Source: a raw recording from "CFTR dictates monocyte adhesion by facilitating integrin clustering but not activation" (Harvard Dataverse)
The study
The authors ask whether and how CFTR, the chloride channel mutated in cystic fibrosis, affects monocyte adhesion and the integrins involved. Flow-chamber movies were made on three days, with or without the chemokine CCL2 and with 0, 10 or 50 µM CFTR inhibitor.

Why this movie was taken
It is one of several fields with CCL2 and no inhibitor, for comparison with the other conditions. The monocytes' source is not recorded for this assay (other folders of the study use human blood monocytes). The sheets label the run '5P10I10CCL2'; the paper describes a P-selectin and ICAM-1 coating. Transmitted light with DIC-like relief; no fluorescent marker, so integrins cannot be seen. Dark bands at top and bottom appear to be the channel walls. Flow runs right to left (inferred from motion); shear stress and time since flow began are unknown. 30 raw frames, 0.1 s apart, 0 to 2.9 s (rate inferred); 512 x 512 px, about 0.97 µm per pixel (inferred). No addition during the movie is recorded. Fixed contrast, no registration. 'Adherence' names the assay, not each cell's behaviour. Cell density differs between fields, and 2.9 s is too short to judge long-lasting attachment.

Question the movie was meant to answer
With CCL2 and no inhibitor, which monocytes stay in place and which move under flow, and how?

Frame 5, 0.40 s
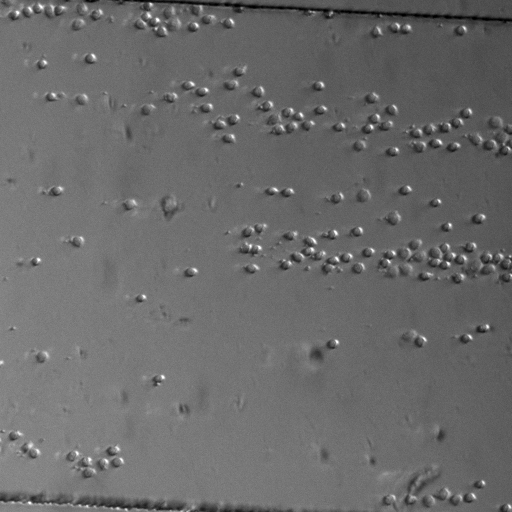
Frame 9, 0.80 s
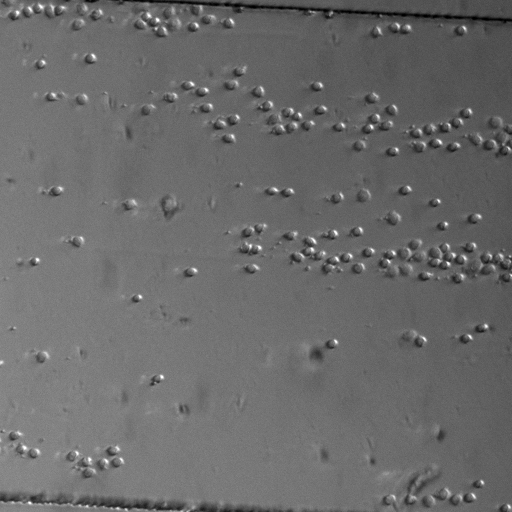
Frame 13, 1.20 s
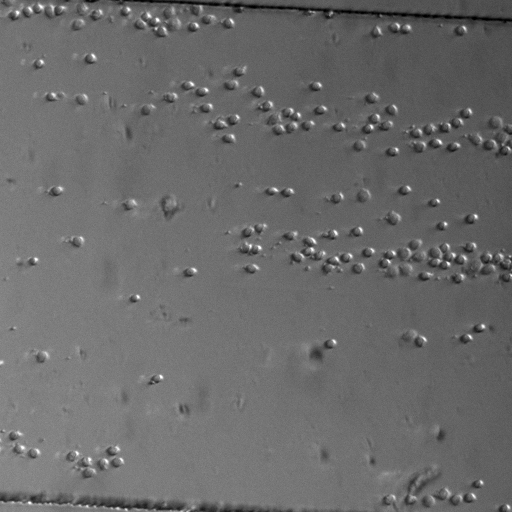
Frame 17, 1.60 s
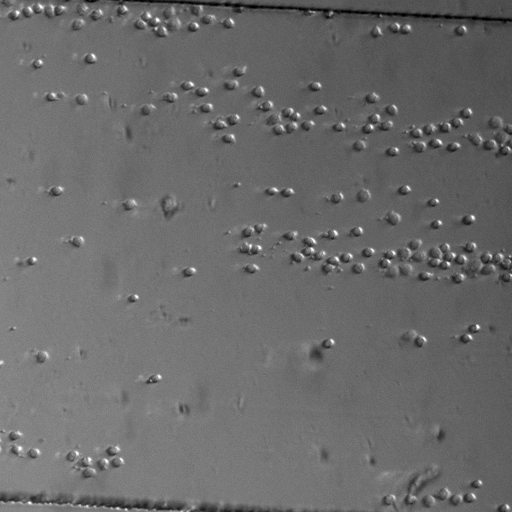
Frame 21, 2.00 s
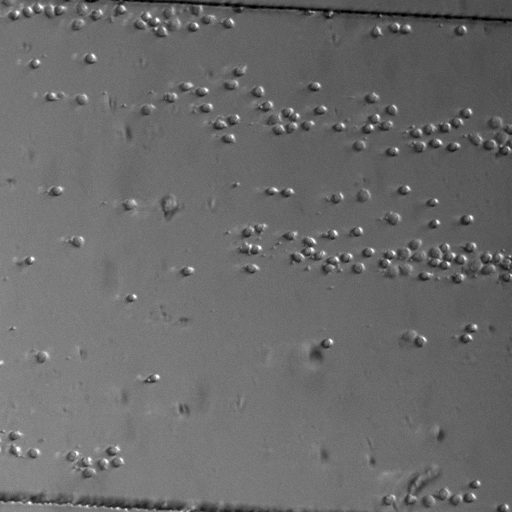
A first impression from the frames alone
Bond failures cluster in shared 0.1 s intervals, about 0.6-0.7 s apart. Seen: two failures share the 0.7-0.8 s interval (one cell lost from the central band, one lifting off beside the upper wall). Two more share 2.0-2.1 s (one band cell lost, one isolated cell jumping about 7 µm far across the channel). The other abrupt events fall near 0.1-0.2 s (lower-wall hop) and 1.4-1.5 s (jump of nearly 4 µm). Two rollers above the central band also take a larger than usual step at about 0.7-0.8 s. Inference: a small recurring drag pulse, such as a pump stroke, could break only the cells already near failure while the rest hold. The notes treat each event as independent chance breakage. With so few events, coincidence is a serious alternative.

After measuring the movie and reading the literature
No clear shared rhythm in monocyte slips
A few monocytes do slip or let go in the same tenth of a second, but tracking 15 separate moving cells shows no common beat in this movie, and large slips the first reader missed fall off the proposed rhythm; only a very faint pulse of the flow, hinted at in two of five other fields, remains possible.

What speaks for a pulse comes first. The reader's own event list fits a beat (p=0.0026), twelve onsets cluster more than uniform timing (p=0.014), and two of five other fields have nominal power at 0.72 s (p=0.03 and 0.013). The first is post hoc and the last does not survive correction for six movies. Free-cell streaks, the direct gauge of flow, could not settle it, and losses in other fields could not be counted.

Monocytes rolling on selectin move unevenly: an attachment gives way, the cell lurches, and another catches it. The abrupt events listed by the first reader are all visible. A band cell vanishes and an upper-wall cell lifts off between 0.7 and 0.8 s. Another band cell is swept away, leaving a streak, while an isolated cell jumps 7.2 px between 2.0 and 2.1 s.

A drag pulse should push every roller at once. It does not. Only 5 of 15 separately tracked movers exceed 1.5 times their usual step at each shared interval; across the four proposed intervals the total is 18 against 14.0 +/- 2.6 in shuffled tracks (p=0.087). Their mean correlation is -0.0045 (p=0.56), and no 0.58 or 0.72 s power stands out. Of nine large jump onsets, four fall outside the reader's intervals, including 2.0 px steps at 1.2-1.3 and 2.3-2.4 s. Cells failing at 2.0-2.1 s had already begun slipping, as gradual loss of hold would give. That molecular cause is inferred; no bond is visible.

My earlier suggestion that close neighbours slip together is withdrawn: it disappeared when near-duplicate tracks were merged (r=0.27 to -0.004).

Artefacts. These are raw frames without projection or averaging, and 144 static cells hold still to about 0.01 px per interval, so the events are not stage motion. What can create the apparent rhythm is the excerpt: 2.9 s holds four cycles of a 0.65 s beat, times are rounded to 0.1 s, and events were chosen by eye.

Limits. In this movie a 1.5-fold pulse is found only 109 times in 200 and a 1.3-fold pulse 42. The claim is therefore that no pulse is shown, not that flow was perfectly steady; a weak one remains possible.

The source paper could not be opened and the record mentions neither pump nor timing. The nearest paper opened, PMC4928115, already describes microjumps on tether breakage in neutrophils. Nothing new is left once synchrony fails.

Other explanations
1. Recurring drag pulse breaking the weakest cells, about 8% as the cause of these events. For: reader's list (post hoc p=0.0026), NA field 5 (p=0.03 at 0.72 s) and inhibitor field 8 (p=0.013 at 0.72 s; pairwise r=0.04, p=0.047). Against: 10 of 15 movers do not step up at either shared interval; off-beat jumps; no signal in this movie or the three other CCL2 fields. In NA field 5 an injected x1.2 pulse was found 178/200 times and x1.1 74/200 (false positives 9/200), so anything there is probably small; a pulse below about x1.5 in the main movie is not excluded.
2. One non-repeating disturbance near 2.0-2.1 s, about 7%. For: three separated cells. Against: only 5 of 15 movers rise above 1.5x their median then, and the median step is not raised (0.23 px).
3. Neighbour coupling or passing cells striking others: possible for single pairs, not supported in general. The first estimate (r=0.27, 6 pairs under 40 px) vanished when tracks closer than 20 px were merged (r=-0.004, 4 pairs, p=0.48).
4. Stage jerk, dropped frame or tracking artefact: under 3% for the visible events; static cells hold still.

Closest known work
PMC4928115 (passages opened) is nearest: neutrophils rolling on P-selectin, where each tether break gives a short acceleration, a 'microjump'. Same: abrupt forward steps of rolling leukocytes. Differs: neutrophils, labelled membranes; passages read do not test synchrony between cells. Nothing is left as new once synchrony fails.
PMC7231304 (passages opened): stepper-motor syringe pumps give unstable flow. Same: the proposed cause exists in general. Differs: no cells, and this study's pump is unknown.
PMC13685610 (passages opened): actin cortex and integrin clustering; nothing on event timing in passages read.
PMC8230032 (not opened; abstract opening): review of neutrophil tethers.

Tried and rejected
- Neighbour coupling, claimed in my first draft, is withdrawn: it depended on tracks under 20 px apart, including one cell tracked twice.
- Automatic loss detection missed both band losses in the main movie; its output is not used.
- NA field 5: strong synchrony (r=0.007, p<0.001; peaks at 0.48 and 0.22-0.36 s) fell to r=0.002, p=0.08-0.10 without the noisy reference from 32 static cells; read as reference noise. The 0.72 s bin, however, is nominal without the reference (p=0.03-0.07) and weaker with it (p=0.08-0.17), so it is reported.
- Pooled sparse fields: 0.72 s p=0.25, 0.58 s p=0.20, 0.48 s p=0.007 of 13 bins, uncorrected; not pursued.
- Inhibitor field 8 also showed r=0.15, p=0.027 for pairs 40-100 px apart; one of many bins.
- Free-cell streaks as a pulse gauge: inconclusive. One cell had lengths 118, 110 and 105 px over 1.1-1.4 s; in one lane a cell near 1.8 s moved about 210 px per frame and another near 2.1 s about 265 px, which would suit a pulse, but they are different cells at unknown heights. A check profiles were too noisy.
- The first power test used an approximate threshold; a check replaces it with a shuffled threshold and a no-pulse control.

